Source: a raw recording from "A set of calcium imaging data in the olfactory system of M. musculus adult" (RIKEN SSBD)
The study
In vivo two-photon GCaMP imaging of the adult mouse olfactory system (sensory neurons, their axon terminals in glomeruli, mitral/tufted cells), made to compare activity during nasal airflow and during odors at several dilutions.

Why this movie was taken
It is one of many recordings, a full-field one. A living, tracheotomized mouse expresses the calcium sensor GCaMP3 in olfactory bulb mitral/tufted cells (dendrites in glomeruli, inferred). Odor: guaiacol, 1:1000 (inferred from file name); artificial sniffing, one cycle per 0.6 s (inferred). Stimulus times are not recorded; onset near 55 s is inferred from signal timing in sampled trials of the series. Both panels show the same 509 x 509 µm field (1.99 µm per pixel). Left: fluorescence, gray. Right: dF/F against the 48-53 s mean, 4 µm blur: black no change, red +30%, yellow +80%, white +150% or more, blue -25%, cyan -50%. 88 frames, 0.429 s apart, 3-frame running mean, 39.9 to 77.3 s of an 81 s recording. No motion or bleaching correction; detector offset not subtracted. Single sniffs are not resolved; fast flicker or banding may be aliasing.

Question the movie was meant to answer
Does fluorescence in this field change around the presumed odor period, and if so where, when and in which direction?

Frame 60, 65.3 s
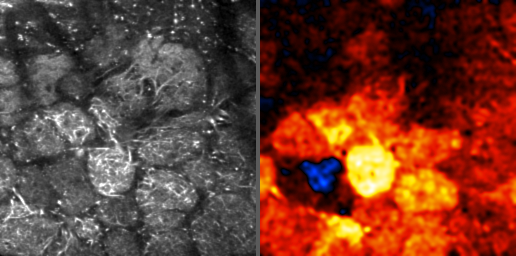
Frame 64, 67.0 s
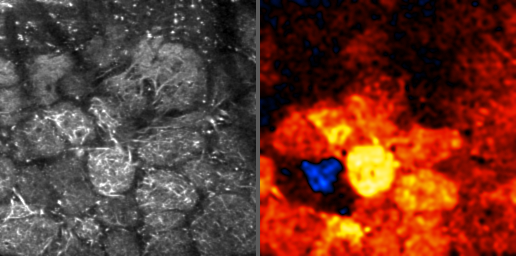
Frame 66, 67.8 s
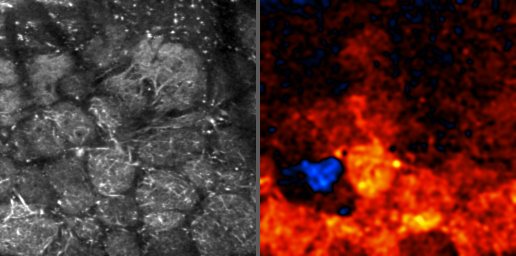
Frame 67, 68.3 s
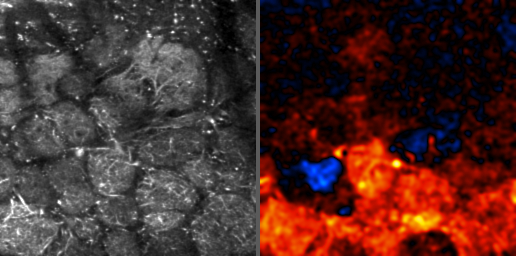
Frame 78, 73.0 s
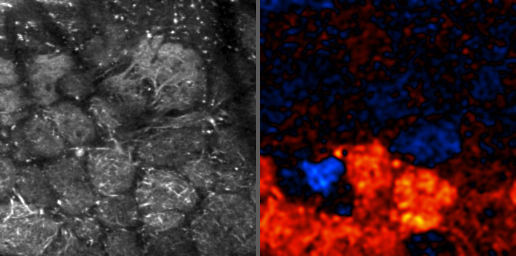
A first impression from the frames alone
A glomerulus builds slowly through the odor, steps up at switch-off and then waves for 10 s. Seen: it climbs from about +20% to about +50% while its neighbours decline, rises to about +70% at 67.8 s as others switch off, then waxes and wanes, strongest near 74.3 s. It also had an isolated rise of about 2 s near 43.3 to 44.6 s, before odor, so slow bursts may be its own property. Inference: slowly building tufted-cell excitation, facilitating receptor input, or a late-arriving low-affinity drive. The pre-odor burst favours a circuit prone to bursting that the odor pushes into repeated bursts.

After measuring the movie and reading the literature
One glomerulus waxes and wanes after the smell
In one mouse smelling guaiacol, one small glomerulus slowly brightens while its strong neighbours fade, then keeps swelling and fading every few seconds for about 10 seconds after the smell seems to end, in three of three recordings, with no consistent timing from one recording to the next.

What is missing comes first. No sensory-terminal signal, air-only trial or breathing trace exists, so the cause cannot be tested. The reported step at odor switch-off occurs in 1 of 3 trials: it is a wave that happened to peak then. A regular rhythm is not established either (p 0.03 to 0.61 by trial and noise model).

What is seen is solid and repeats. A small oval glomerulus below the streaked one responds briefly at odor onset, sags to about +20%, then climbs to about +44% late in the odor. The rise is 39, 24 and 19 points in the three guaiacol trials, while the streaked glomerulus falls by 56-59 points. When most of the field drops near 67 s, this glomerulus stays high and swells and fades until the movie ends, with 3, 4 and 4 large late peaks. Of 19 other boxes in the field, none does this in all three trials; a lower-left neighbour does in two and a left-edge glomerulus in two, with fewer peaks. The whole glomerulus moves together (r 0.97-0.99).

The display did not make the waves. Every box shares the same 3-frame running mean, yet most show no large late peaks. Sniff aliasing predicts 0.66 Hz, and the neighbours show that ripple during odor; the waves lie at 0.24-0.37 Hz. Lateral motion is at most 0.35 px. Smoothing may exaggerate regularity, so 'recurring slow waves' is the safe wording.

The likeliest reading, about even odds, is a burst-prone local network driven by slowly building excitation. Wave times do not agree between trials, and small bursts precede odor in two of three. Evidence against: only three short trials support the lack of locking; post-odor correlations are also low in neighbours that have little signal; and another glomerulus has pre-odor bursts without later waves. Fluctuating input from receptor neurons is the main rival.

The ramp and persistence are known: facilitating and prolonged glutamate drive in single glomeruli (PMC8059884) and slow-rising mitral and interneuron responses to long odors (PMC4219419), where tufted cells mostly adapt. Slow bursting is known in the accessory bulb (PMC7244196) and, through citations in PMC3166066, in main-bulb slices. What may be new is a wave train in one main-bulb glomerulus in vivo that outlasts odor without consistent timing. It rests on one glomerulus in one field, and the source paper was not readable.

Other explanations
1. Slow or fluctuating receptor or external-tufted input (about 33%). For: facilitating and prolonged glutamate drive occurs in single glomeruli, and glutamate and calcium match closely there (PMC8059884), so the ramp may simply be input. Against: odor-locked input should repeat its wave times, which it does not; spontaneous input fluctuation is not excluded.
2. Coupling with, or shared signal from, neighbours (about 8%). The x 123, y 245 neighbour co-varies (r 0.82, 0.79) in trials 4 and 6, -0.30 in main; lag changes sign.
3. Sniff aliasing (about 3%). Predicted 0.66 Hz; neighbours show 0.65-0.68 Hz during odor (positive control); the waves are at 0.24-0.37 Hz after odor.
4. Breathing or heartbeat aliasing, motion or focus (about 4%). Variable breathing could alias to 0.3 Hz, but should reach more ROIs; shifts 0.35 px or less; the streaked glomerulus next to it correlates -0.06 to 0.44. Axial motion cannot be measured directly.
5. Smoothing artefact (about 2%). A 3-frame running mean can make noise look wavy; it can create the appearance of rhythm, which is why no rhythm is claimed. It cannot create swings of 13-49% in one ROI when 15 of 19 others, equally smoothed, have no peak over 12%.
6. OFF response: rejected, 1 of 3 trials.

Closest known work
PMC8059884 (opened at passages), nearest: single-glomerulus glutamate and calcium in M/T dendrites; facilitating rises, and prolonged increases after odor, consistent over repeats. Same: ramp and persistence. Left as new: recurrent slow waves without consistent timing.
PMC4219419 (opened at passages): 15 s odors; over 70% of tufted responses peak within 3 s and adapt, mitral cells and interneurons include slow or continuing rises. Same: ramp. Differs: single cells, no waves in the passages read; leans against tufted cells.
PMC7244196 (opened at passages): glomerulus-specific slow calcium rhythm in the accessory bulb (slice bursts about 0.06 Hz, 6-9 s). Same: glomerulus-specific slow bursting. Differs: other bulb, at rest, slower.
PMC3166066 (opened at passages): rat main bulb; a few units oscillate over minutes, mostly unchanged by nerve block; it cites slice work in which slow population bursts of mitral cells are synchronized with external tufted cells. Same: slow bursting not needing receptor input is known. Differs: single units or slices, no odor. This lowers the novelty.
PMC3578271 (opened at passages): OFF responses timed to offset; not so here.
PMC3610170 (opened at passages): calcium follows sniffs and offset sniff bursts in awake mice; sniffing here is artificial.
Not opened, seen as references: Matsumoto 2009 (persistent mitral discharge), Patterson 2013 (odor afterimage).

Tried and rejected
Switch-off step: rejected, 1 of 3 trials. Strict rhythm: not established. Sniff aliasing: alias found in neighbours at the predicted frequency, not the wave. Lateral motion, duplicates, saturation: rejected. Neighbour as fixed driver: lag sign inconsistent. Uniqueness: tested in 19 other ROIs; no other waves in all three trials, two wave in some. Pre-odor bursts as a marker of this glomerulus: not specific. ROIs are hand-placed boxes on one field, the edge one narrower, and not all separate glomeruli. Percentages are approximate: palette decoding is piecewise-linear and detector offset is not subtracted.

